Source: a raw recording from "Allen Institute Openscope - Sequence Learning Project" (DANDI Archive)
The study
Head-fixed mice on a running wheel passively watch three 2 s greyscale natural movie clips (A, B, C) while multi-plane two-photon microscopy images four visual cortical areas at two depths each. Random-order sessions precede and follow training sessions, in which A-B-C repeats for 50 min, followed by 20 min of random order.

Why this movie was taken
One of many recordings, not chosen for what it shows. Awake male mouse 686381 (Cux2-CreERT2;Camk2a-tTA;Ai93 GCaMP6f), 132 days old, two earlier training sessions on record; random-order part, 66 min into the session. Lateromedial visual cortex (LM), 259 µm deep. GCaMP6f in upper-layer excitatory neurons brightens when a cell fires. Left: fluorescence, fixed contrast. Right: dF/F against each pixel's median in this clip, 0% (black) to 28% (white); flickering speckle is noise. 142 frames, 0-59.33 s, about 0.42 s apart, each averaging 4 raw frames; motion-corrected by the authors, smoothed; no bleaching correction. Pixel 1.19 µm. Stimuli last 2 s, back to back. Onsets (s): A 20.8, 34.8, 38.8, 42.8, 46.8, 50.8; B 12.8, 14.8, 22.8, 24.8, 56.8; C 0.8, 2.8, 4.8, 8.8, 10.8, 32.8, 52.8, 54.8; grey at start (from -1.2), 6.8, 16.8, 18.8, 26.8, 28.8, 30.8, 36.8, 40.8, 44.8, 48.8, 58.8. Running speed 0 cm/s except 1 cm/s at 12-15 and 36-39 s (3 s means).

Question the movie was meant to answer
Does activity in this LM field change with the clips, grey screen or running, and if so when and where?

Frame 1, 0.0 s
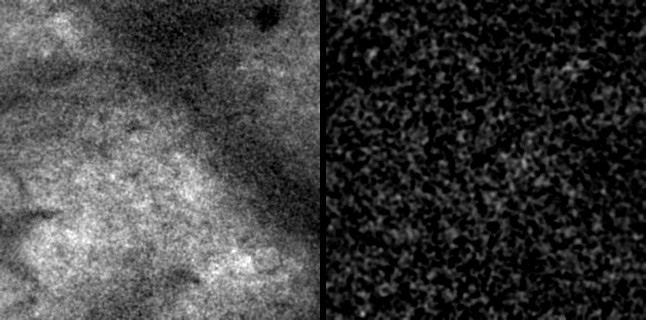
This field of lateromedial visual cortex holds upper-layer excitatory neurons, packed in a felt of dendrites and axons and fed by blood vessels. The Cux2 driver puts GCaMP6f in these cells; at 259 µm they probably lie in deep layer 2/3 or near layer 4. When a neuron fires, calcium enters through voltage-gated channels and binds the sensor, which brightens within tens of milliseconds and fades over several hundred, so each frame shows recent spiking rather than single spikes. LM receives much of its drive from primary visual cortex, and in other work its neurons respond selectively to moving and textured patterns, with gain that shifts with arousal and running. The mouse has already seen A-B-C many times; random order now tests whether cells follow clip content, grey or locomotion.

At present the population is quiet. The mouse is still and has viewed grey for 1.2 s, and dF/F shows only speckle, with no cell body or patch clearly above it. Resting fluorescence comes mostly from diffuse neuropil, with few distinct somata. The broad dark diagonal band is probably the shadow of a surface vessel absorbing light, and the small dark disc probably a vessel in cross-section, so weak signal there need not mean silent neurons. Clip C begins at 0.8 s.

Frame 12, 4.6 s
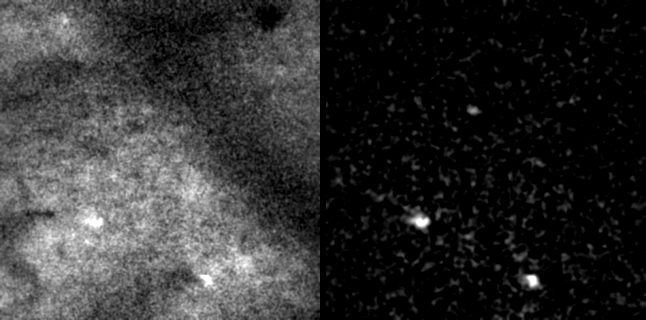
Single neurons now begin to fire while most of the population stays quiet, a sparse pattern typical of upper-layer excitatory cells. During the first clip C, a central source flashes at 1.3 s, a cell near the field's edge at 1.7-2.1 s and another, in the upper left, at 2.5 s; all soon fade, consistent with brief bursts. A third, soma-sized source in the lower left is faintly up at 2.5 s and strong at 2.9 s. Its dF/F sags from about 19% to 12% by 4.2 s and climbs back to 19% at 4.6 s, so it probably kept spiking into the second C and then burst again. Another beside the dark vessel segment, lower right, joins only at 4.6 s.

The lower-left cell rises before the second onset at 2.8 s and again 1.8 s into the second C, so late C content may drive it; spontaneous firing is still possible. The lower-right cell did not light at the matching moment of the first C, so its response is not reliably clip-locked. The mouse is still, so running cannot explain either. Diffuse signal falls 1.7-1.8 s into both Cs, by about as much in absolute terms in the vessel shadow as in bright tissue. The tissue stays in register, so leaking monitor light is likelier than quieter neuropil or motion.

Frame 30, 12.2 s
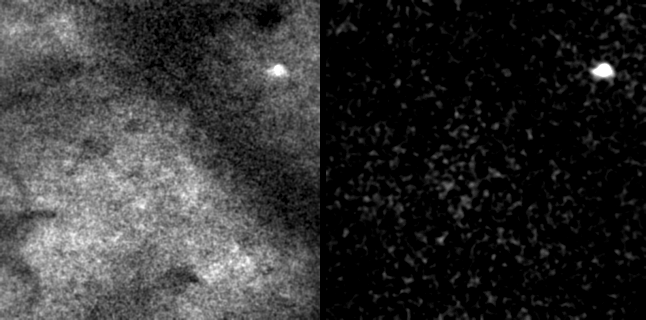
Firing stays sparse and passes between a few neurons, and one of them now appears to track clip content. The lower-left neuron peaks again at 5.0 s, is nearly dark 1.1 s into the third C, faint at 6.7 s and clear at 7.2 s, dark at 9.7 s and bright at 10.9 s, as the fourth C gives way to the fifth. After each of the four completed Cs it has peaked 2.1-2.4 s from onset, at one unmoving soma-sized spot, which strengthens the late-C reading. In V1, natural movie clips evoke brief firing episodes that recur at fixed times (PMC8397750), and this cell behaves in that way.

A neuron beyond the vessel shadow, upper right, starts as the fourth C begins, is strong 0.5 s in, nearly gone at 10.9 s and strong again at 12.2 s, 1.4 s into the fifth. Its bursts fall at different moments of the clip and it was dark in the third C, so C content alone does not time it. The lower-right cell fires twice, at 4.6-5.9 and 6.7-7.2 s, each burst starting about 1.8 s into a C, but it skipped the first and fourth. A central source also lights during grey at 7.6-8.0 s. The mouse remains still, so locomotion cannot explain these changes.

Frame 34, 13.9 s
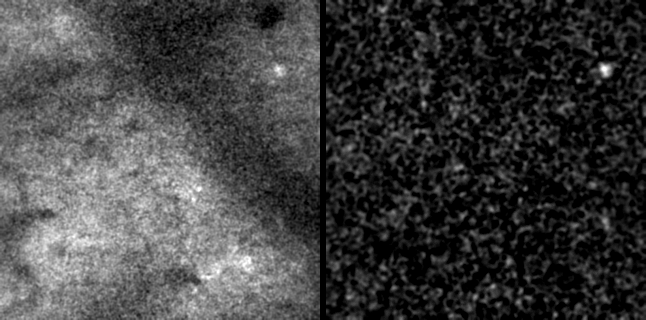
Several neurons now fire close together as the fifth C ends, the densest cluster so far, and their activity fades during the first B. At 12.6 s, 1.8 s into C, the cell beside the lower-right vessel lights up together with the lower-left neuron and a separate source next to it. The lower-left neuron peaks at 13.0 s, is weaker at 13.5 s and gone by 13.9 s, as expected from a brief burst followed by calcium clearance. It has now fired around the end of all five Cs, whatever came next (C, grey or B), so late C content or the end of C is a likely drive. The lower-right cell has joined late in three of the five, a variable late-C response at best.

The upper-right neuron declines over 1.7 s, probably through tapering spikes that outlast the clip change. A lower-middle source lights at 13.0 s, 0.2 s into B, and a faint lower-right one at 13.9 s, 1.1 s in; one presentation cannot link either to B. Broad, weak signal rises by 13.9 s, including within the vessel shadow, without tissue displacement, so monitor light or neuropil could contribute but motion is unlikely. Slight running averaged over 12-15 s overlaps the clip change, so the two cannot be separated here.

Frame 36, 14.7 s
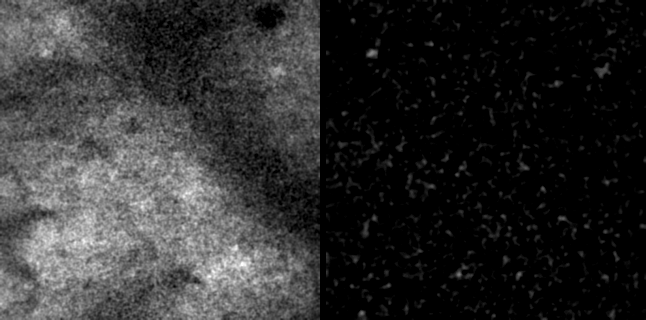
The upper-right neuron is finishing its burst while the rest of the population falls nearly silent late in the first B. Its signal drops by 14.3 s and is only a faint patch at 14.7 s, about 2.5 s after its peak. GCaMP6f normally clears faster than that, so the cell probably kept firing at a falling rate across the C-to-B change.

A small source in the upper left appears at 14.7 s, 1.9 s into B. A brief burst late in B would explain it, but one presentation cannot show a preference.

The broad signal of 13.9 s falls by 14.3 s and drops below baseline at 14.7 s, in the vessel shadow nearly as much as in bright tissue. The tissue pattern stays the same and in register, so a shift of the imaged plane is not supported. Less light from the monitor at this point of the clip would lower shadow and tissue together; quieter neuropil remains possible but should be weaker in the shadow.

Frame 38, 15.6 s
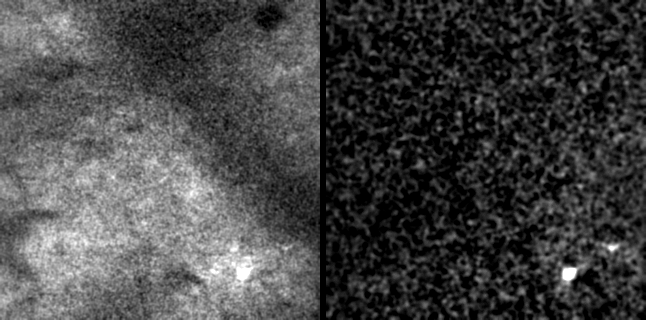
Two neurons near the lower-right vessel now switch on together while the rest of the population stays quiet. Both are dark 0.3 s into the second B and lit at 0.8 s. The larger, soma-sized one saturates the dF/F scale and stands out in raw fluorescence too, so it probably fired a strong burst within the last half second. The smaller may be a second soma or a process cut by the plane. B content could drive them, but neither was lit 0.7-1.1 s into the first B, and slight running in the same 3 s average is a competing influence.

A weaker response does repeat: the lower-middle source that lit 0.2 s into the first B is faintly up again at 15.1 s, 0.3 s into this one, so early-B drive is possible there. The upper-right neuron's burst has ended by 15.1 s, and the small upper-left source, still faintly present then, is gone by 15.6 s.

Diffuse signal recovers everywhere, by the same absolute amount in the vessel shadow as in bright tissue, with no displacement. An added light from the monitor fits that better than neuropil or movement.

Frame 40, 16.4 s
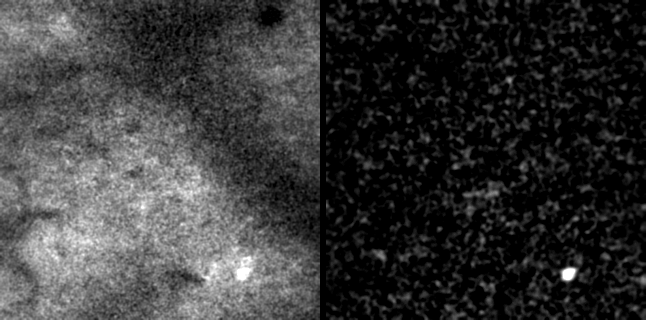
One neuron near the lower-right vessel keeps firing, or clears its calcium slowly, through the second half of the second B. It stays at the top of the display range in dF/F and in raw fluorescence from 0.8 to 1.6 s into the clip; saturation hides any early decline, so a strong burst and sustained spiking both remain possible. Its flattened companion lengthens slightly at 16.0 s, more like a process or grazed soma, and is gone by 16.4 s, as expected if a short burst ended and GCaMP6f cleared.

A faint source farther from the vessel is up at 16.0 s, 1.2 s into B, at the spot that was faintly lit 1.1 s into the first B; it may be a weak B-driven cell. The large neuron was dark throughout the first B, so it is not reliably B-locked.

Diffuse signal falls by 16.4 s, equally in the vessel shadow and in bright tissue, and the tissue does not move, so the companion's loss need not reflect a shift of the imaged plane. The mean running speed is now 0 cm/s. Grey begins at 16.8 s.

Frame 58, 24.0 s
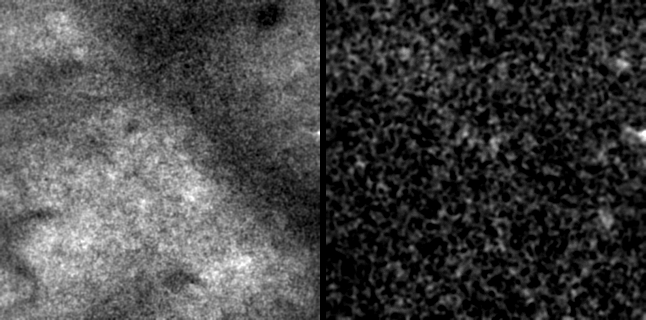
Grey screen does not silence this population: different neurons fire during it, then activity passes to others as A and B follow. The large lower-right neuron fades by 17.7 s, 0.9 s into grey. At 18.9 s three compact sources are strong; the left one has been active since 18.1 s and also lit in grey at 8.0 s, and the upper one has a thin, faint tail, possibly its dendrite. Only a neighbour of the earlier large cell is still bright at 20.2 s, and it is dark 0.7 s into A. With no image content and no running, spontaneous or recurrent drive is likely.

During A, small left-side sources light at 21.5 s and a lower-middle cell from 21.9 s, strongest at 22.3 s; one presentation cannot show A preference. In the next B another lower-middle cell lights 0.3 s in and is strongest at 0.8 s. It was also up 0.2-0.3 s into both earlier Bs and not otherwise, which supports early-B drive. The faint lower-right source returns at 24.0 s, 1.2 s in, for a third B in a row. A right-edge cell is active then too, while the large neuron is silent and so not B-locked.

Diffuse signal falls through A and rises by 24.0 s, almost equally in vessel shadow and bright tissue. The tissue stays still, so monitor light is likelier than neuropil or motion.

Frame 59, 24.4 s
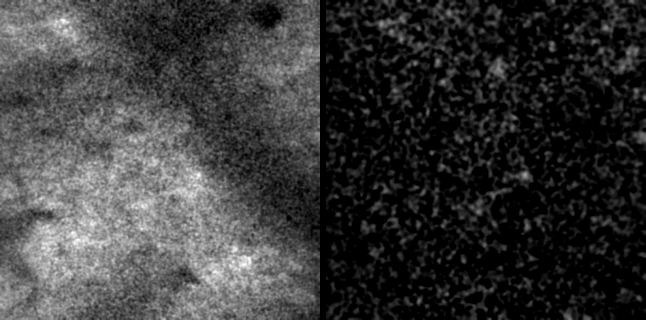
The population returns to near silence late in this B clip, as the right-edge neuron's transient falls to a faint remnant by 24.4 s. Such a brief signal suggests a short burst that ended around 24.0 s, with pumps and buffers then clearing the calcium; losing about half the signal or more in 0.4 s fits GCaMP6f after a few spikes. The tissue holds its position, so the cell has not slipped out of view at the field's edge. The faint lower-right source seen 1.2 s into each B is also fading.

The large lower-right neuron, bright 1.6 s into the previous B, stays dark at the same point in this one, so the same late-B content does not reliably drive it. A few faint spots near the vessel shadow barely exceed speckle and cannot be called firing. Diffuse signal starts to fall in both shadow and tissue, as it did late in earlier Bs. Another B starts at 24.8 s and will test whether the right-edge cell repeats.

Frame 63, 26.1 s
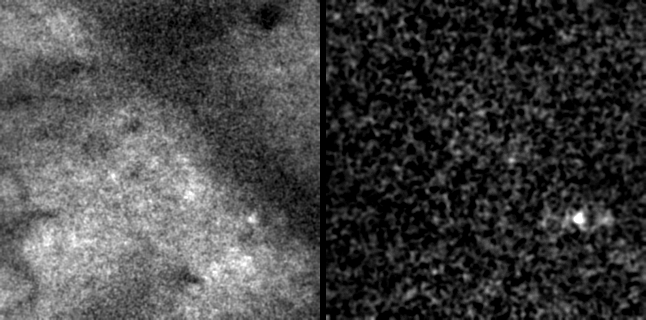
One lower-right neuron starts firing midway through the fourth B, while the rest of the population stays nearly silent. It is dark 0.9 s into the clip and saturates the dF/F scale at 1.3 s, with a matching bright spot in raw fluorescence, so it probably fired a burst within the last half second. It lies about 65 µm from the large neuron of the second B and is a different cell. It was dark in the three earlier Bs, so one transient cannot show B preference.

The weaker source about 30 µm to its side is the one that was faintly lit 1.1-1.2 s into each earlier B. It has now responded in all four, at the same moment and not at other times, so it is probably a weakly but reliably B-driven cell. The lower-middle early-B cell, by contrast, stays dark this time, and the right-edge cell does not repeat either.

Diffuse signal falls by 24.8 s, vessel shadow included, then recovers by 25.7 s. A rise about 1 s into B has accompanied all four presentations without tissue displacement, so it follows the clip. Its strength in the dim shadow favours monitor light over neuropil.

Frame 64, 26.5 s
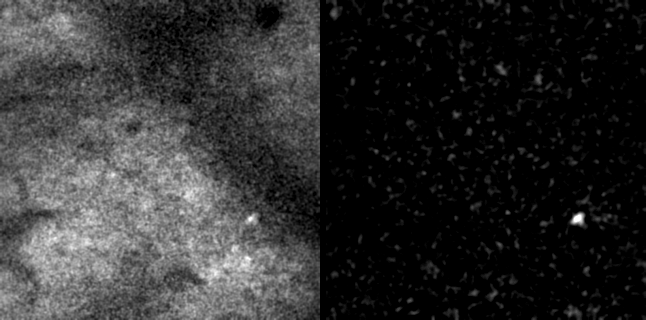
The lower-right neuron keeps firing, or still holds calcium from its burst, as the fourth B ends. It stays saturated on the dF/F scale 1.7 s into the clip, and its raw fluorescence is as bright as at 26.1 s, about 30% above baseline, so it probably fired again rather than simply decaying. The weak B-driven source beside it fades meanwhile, which shows that the two are separate cells rather than one soma and its process.

Because this neuron is not the large cell of 15.6 s, the two B-B pairs do not share a cell that waits for the second B. The large cell has fired in one B of four and this one in a different B, so variable or spontaneous firing explains them as well as stimulus history does.

Diffuse signal drops within 0.4 s, vessel shadow included, as it has late in every B, while the tissue pattern and position hold. A clip-timed change in leaking light fits this; the late dips in A and C then reflect those clips' own brightness changes rather than movement.

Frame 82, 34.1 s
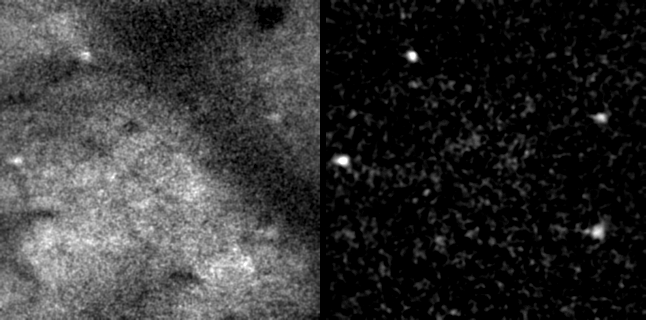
LM neurons keep firing sparsely through 6 s of grey, then four separate cells are bright midway through clip C. The lower-right neuron outlasts B: it falls to half by 26.9 s, flares again at 27.4 s in grey, and only then fades over about 1.5 s, so its firing does not need the clip. The upper-left cell of 14.7 s lights again at 26.9 s, as grey begins, and a source near the vessel shadow is up at 27.8-28.6 s. A few small upper sources are up at 29.0 s, one lower-left cell flashes at 29.9 s, and by 30.3 s nothing stands out. A central neuron is lit continuously from 31.6 to 32.8 s, with a thin streak that is probably a process, which suggests sustained spiking before C can have acted.

At 34.1 s, 1.3 s into C, the cell beyond the vessel shadow lies about 55 µm from the one that fired in earlier Cs, so it is a different neuron. The lower-right source is a neighbour of the B-active cell. Three strong cells during earlier grey caution against calling this C-driven; running is absent.

Diffuse signal also swings during unchanging grey, low at 29.0 s and high at 31.6 s. These swings are three times larger in bright tissue than in the shadow, as expected from neuropil activity, unlike the clip-timed changes.

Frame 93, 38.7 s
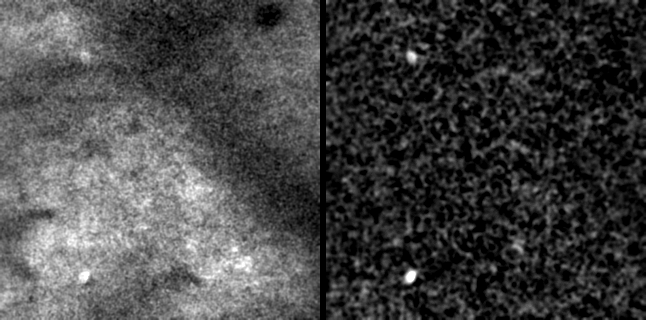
Firing keeps passing between single LM neurons, and one old pattern holds: at 34.9 s the lower-left neuron lights again, 2.1 s after the C onset, as it has after all six Cs. The other C-active cells have faded except one at the left edge. A separate left-side cell also lights at 34.9 s, is strongest 0.5 s into A and stays up until 36.2 s, so it fired across much of A. It did not fire in the first A, so A preference is not shown.

Late in A, at 36.6 s, the cell beyond the vessel shadow that was lit in C fires strongly, with a second upper-right source. It has faded to a remnant by 37.9 s in grey, when the upper-left cell lights at the same spot as in C. That cell is weaker at 38.7 s, while a lower-left source, about 65 µm from the late-C neuron, has climbed to saturation. Both C-active cells therefore also fire outside C, one from late A and one in grey, so spontaneous or recurrent drive is likely for them. Slight running averaged over 36-39 s might contribute, but activity stays confined to a few cells, with no population-wide gain visible.

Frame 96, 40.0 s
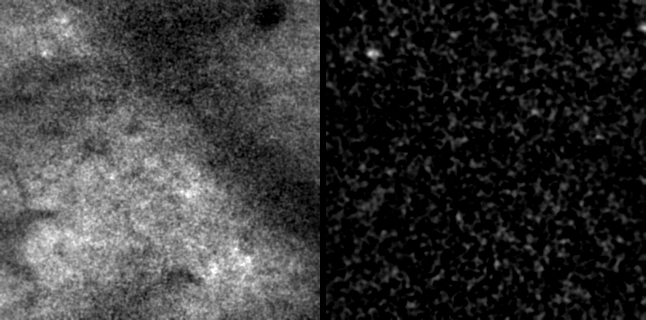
Activity passes from the two grey-active neurons to other sources during the third A, with near silence between. By 39.1 s, 0.3 s into A, the upper-left cell is gone and the lower-left one has dropped from 27% to about 10%. Both had probably stopped firing at the end of grey, and clearance over 0.4 s is ordinary for GCaMP6f after a short burst. The tissue pattern does not change in that step, so no loss of focus is needed.

At 40.0 s, 1.2 s into A, a different upper-left source lights, with a matching raw spot. It is the site that fired late in B at 14.7 s and as grey began at 26.9 s, so it is not an A-specific cell. A faint source also appears at the right edge. Neither was clearly lit midway through the previous A, so A selectivity remains unsupported. Mean running is back to zero.

Diffuse signal is high as A begins and then falls steadily through the clip, nearly as much in the vessel shadow as in bright tissue. The earlier As fell in the same way, so this is timed by the clip, more probably by its light than by neuropil.

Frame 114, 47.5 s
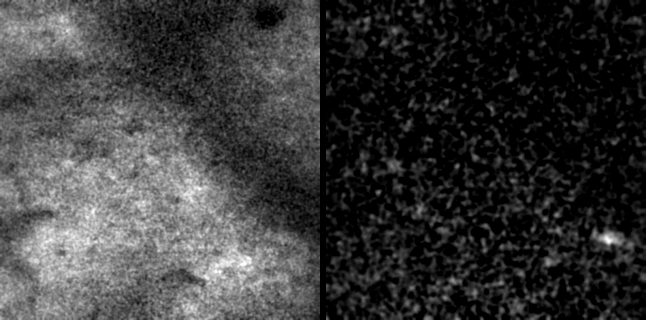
Sparse firing continues as A alternates with grey, and As sampled in mid-clip light different neurons: an upper-left and a right-edge cell at 1.2 s in the third, two upper-middle sources at 1.0 s in the fourth, and one lower-right source 0.7 s into the fifth. A left-edge cell also fires strongly as the fourth A begins, at 42.9-43.3 s. No mid-A cell repeats, which weakens A selectivity there. One upper-right site is weakly up 1.8-2.0 s into two successive As (40.8 and 44.6 s), but it is stronger in grey at 41.7-42.1 s, so a late-A response is uncertain.

Some of the strongest firing falls in grey: a soma-sized cell near the upper-right corner saturates dF/F at 45.9-46.3 s and stands out in raw fluorescence, then is gone by 47.5 s. At 41.7-42.5 s, also in grey, a source at the vessel shadow's edge has a thin tail, probably a dendrite. With no running, recurrent or spontaneous drive is likely.

Diffuse signal rises during grey to 46.3 s, about twice as much in bright tissue as in the vessel shadow, as neuropil activity would; it then falls in the upper field as A runs.

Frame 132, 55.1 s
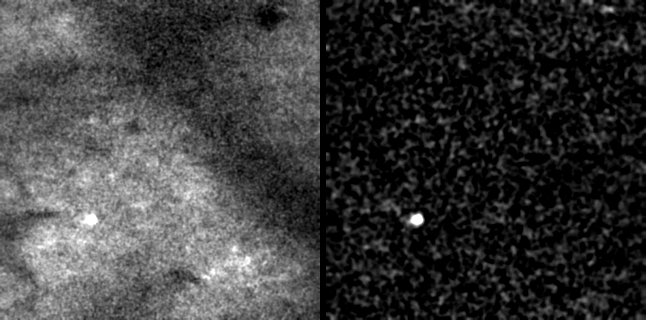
Firing passes through three separate neurons beyond the vessel shadow, then shifts to the left side as A gives way to C, and familiar cells return. The upper-right site that was weakly up late in the last two As starts at 48.4 s, 1.6 s into this one, and is strong at 48.8 s. A neighbour fires in grey at 49.7-50.9 s. The left-edge cell of 42.9 s lights again 0.5 s into the next A, and at 52.6 s the cell beyond the shadow fires strongly 1.8 s in, exactly where it fired in the A at 36.6 s. Late-A drive is therefore possible for two cells, each silent in at least two other As, so neither is reliable.

At 53.9 s, 1.1 s into C, the left-side neuron of 34.9-36.2 s and one by the vessel disc are active, while the late-A cell is a remnant. The lower-left neuron then rises at 54.7 s and saturates at 55.1 s, 1.9-2.3 s after C began. It is the same unmoved soma that fired around the end of every earlier C; the lower-left firing seen in grey at 38.7 s came from another cell about 65 µm away. With no running and seven of seven Cs answered, drive by late C content or its ending is now much likelier than spontaneous spiking.

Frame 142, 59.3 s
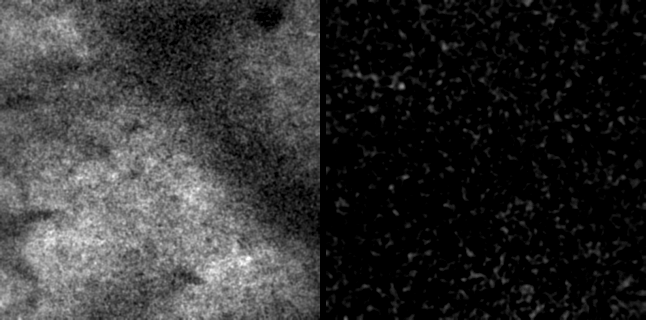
The LM population falls back to near silence as C gives way to B, but the lower-left neuron does repeat, more weakly. Its signal is gone by 56.0 s and rises again to about 12% at 56.8 s, 2.0 s after the second C began, then fades by 57.2 s. It has thus fired around the end of all eight Cs and after no A, B or grey, so late C content, or the end of C, drives it; the smaller response could reflect adaptation or trial-to-trial gain. Between these bursts a weak, irregular patch lies about two somata away, probably processes or an out-of-focus cell, and a right-edge cell flashes at 55.5 s.

During B one left-side neuron lights at 58.5 s, 1.7 s in, at a site that also fired in grey at 8.0 and 18.5 s. The large lower-right cell and the lower-middle early-B cell stay silent, and the weak B-driven source only just rises above speckle 1.3 s in, so those B responses are less dependable.

Diffuse signal rises mid-B and falls late for a fifth time, by similar absolute amounts in vessel shadow and bright tissue, which points to monitor light. Overall, one cell here is reliably clip-locked amid sparse, shifting firing in clips and grey alike, with too little running to test locomotion.

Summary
Upper-layer excitatory neurons in LM combine input from primary visual cortex with recurrent and state-related drive. Spikes admit calcium, which GCaMP6f reports for several hundred milliseconds. Here firing stayed sparse, from none to about four bright cells at a time, and kept moving between cells. The field began nearly silent in grey (0.0 s). A lower-left neuron fired around the end of every C (2.5-5.0, 6.7-7.2, 10.9, 12.6-13.5, 34.9, 54.7-55.1 and 56.8 s). A neuron beyond the vessel shadow fired at 8.8-14.3 s, and several cells clustered as C gave way to B (12.6-13.0 s). Two different lower-right neurons, about 65 µm apart, fired strongly in the second and fourth Bs (15.6-16.8 and 26.1-28.6 s), the later one continuing into grey. Grey brought comparable bursts: three sources at 18.9 s, a central neuron at 31.6-32.8 s, two left-side cells at 38.3 s and an upper-right cell at 46 s. One cell fired late in two of six As (36.6, 52.6 s). The field ended nearly silent (59.3 s).

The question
Partly answered: yes for clips in a few cells, no for grey as a whole, untested for running. The lower-left neuron responded about 1.9-2.3 s after all eight C onsets (12-20% dF/F) and after no other stimulus (at most 6%). As the next stimulus varied, C itself drives it, through late content or its ending. A faint lower-right source rose 1.1-1.3 s into four of five Bs, and a lower-middle cell fired early in three of five, neither elsewhere. Most other cells were not clip-locked; the large lower-right cell fired in one B of five. Grey did not silence the field: bright sources averaged 0.9 per frame in grey and in C, against 0.7 in B and 0.6 in A. With five to eight presentations per clip, weaker preferences may be missed. Running stayed at or below 1 cm/s.

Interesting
1. The lower-left neuron marks the end of C with high reliability in a field that otherwise looks erratic. Brief episodes at fixed movie times are known in V1 (PMC8397750). Confidence that it is C-locked is high. Whether late frames or the clip's offset drive it is open, because the signal rises at 1.7-1.9 s and frames last 0.4 s. Test with C cut short or followed by a frozen last frame.

2. Diffuse signal follows each clip with its own time course: falling through A, peaking about 1.1 s into B and 0.5 s into C (clip identity and time explain 70% of its variance). The change is equal in absolute size in the dimmest and brightest tissue, whereas swings in grey scale with tissue brightness. The tissue does not shift, and similar time courses appear in some other recordings, including V1. Leaking monitor light therefore probably causes most of the clip-timed part, and neuropil the grey swings. Confidence is moderate; test with the laser off or the monitor shielded.

3. One cell beyond the vessel shadow fired strongly 1.8 s into two of six As (36.6, 52.6 s) but also in C (34.1 s). This could be an unreliable late-A response or chance. Confidence is low; test with many more As, with pupil recordings to track arousal.

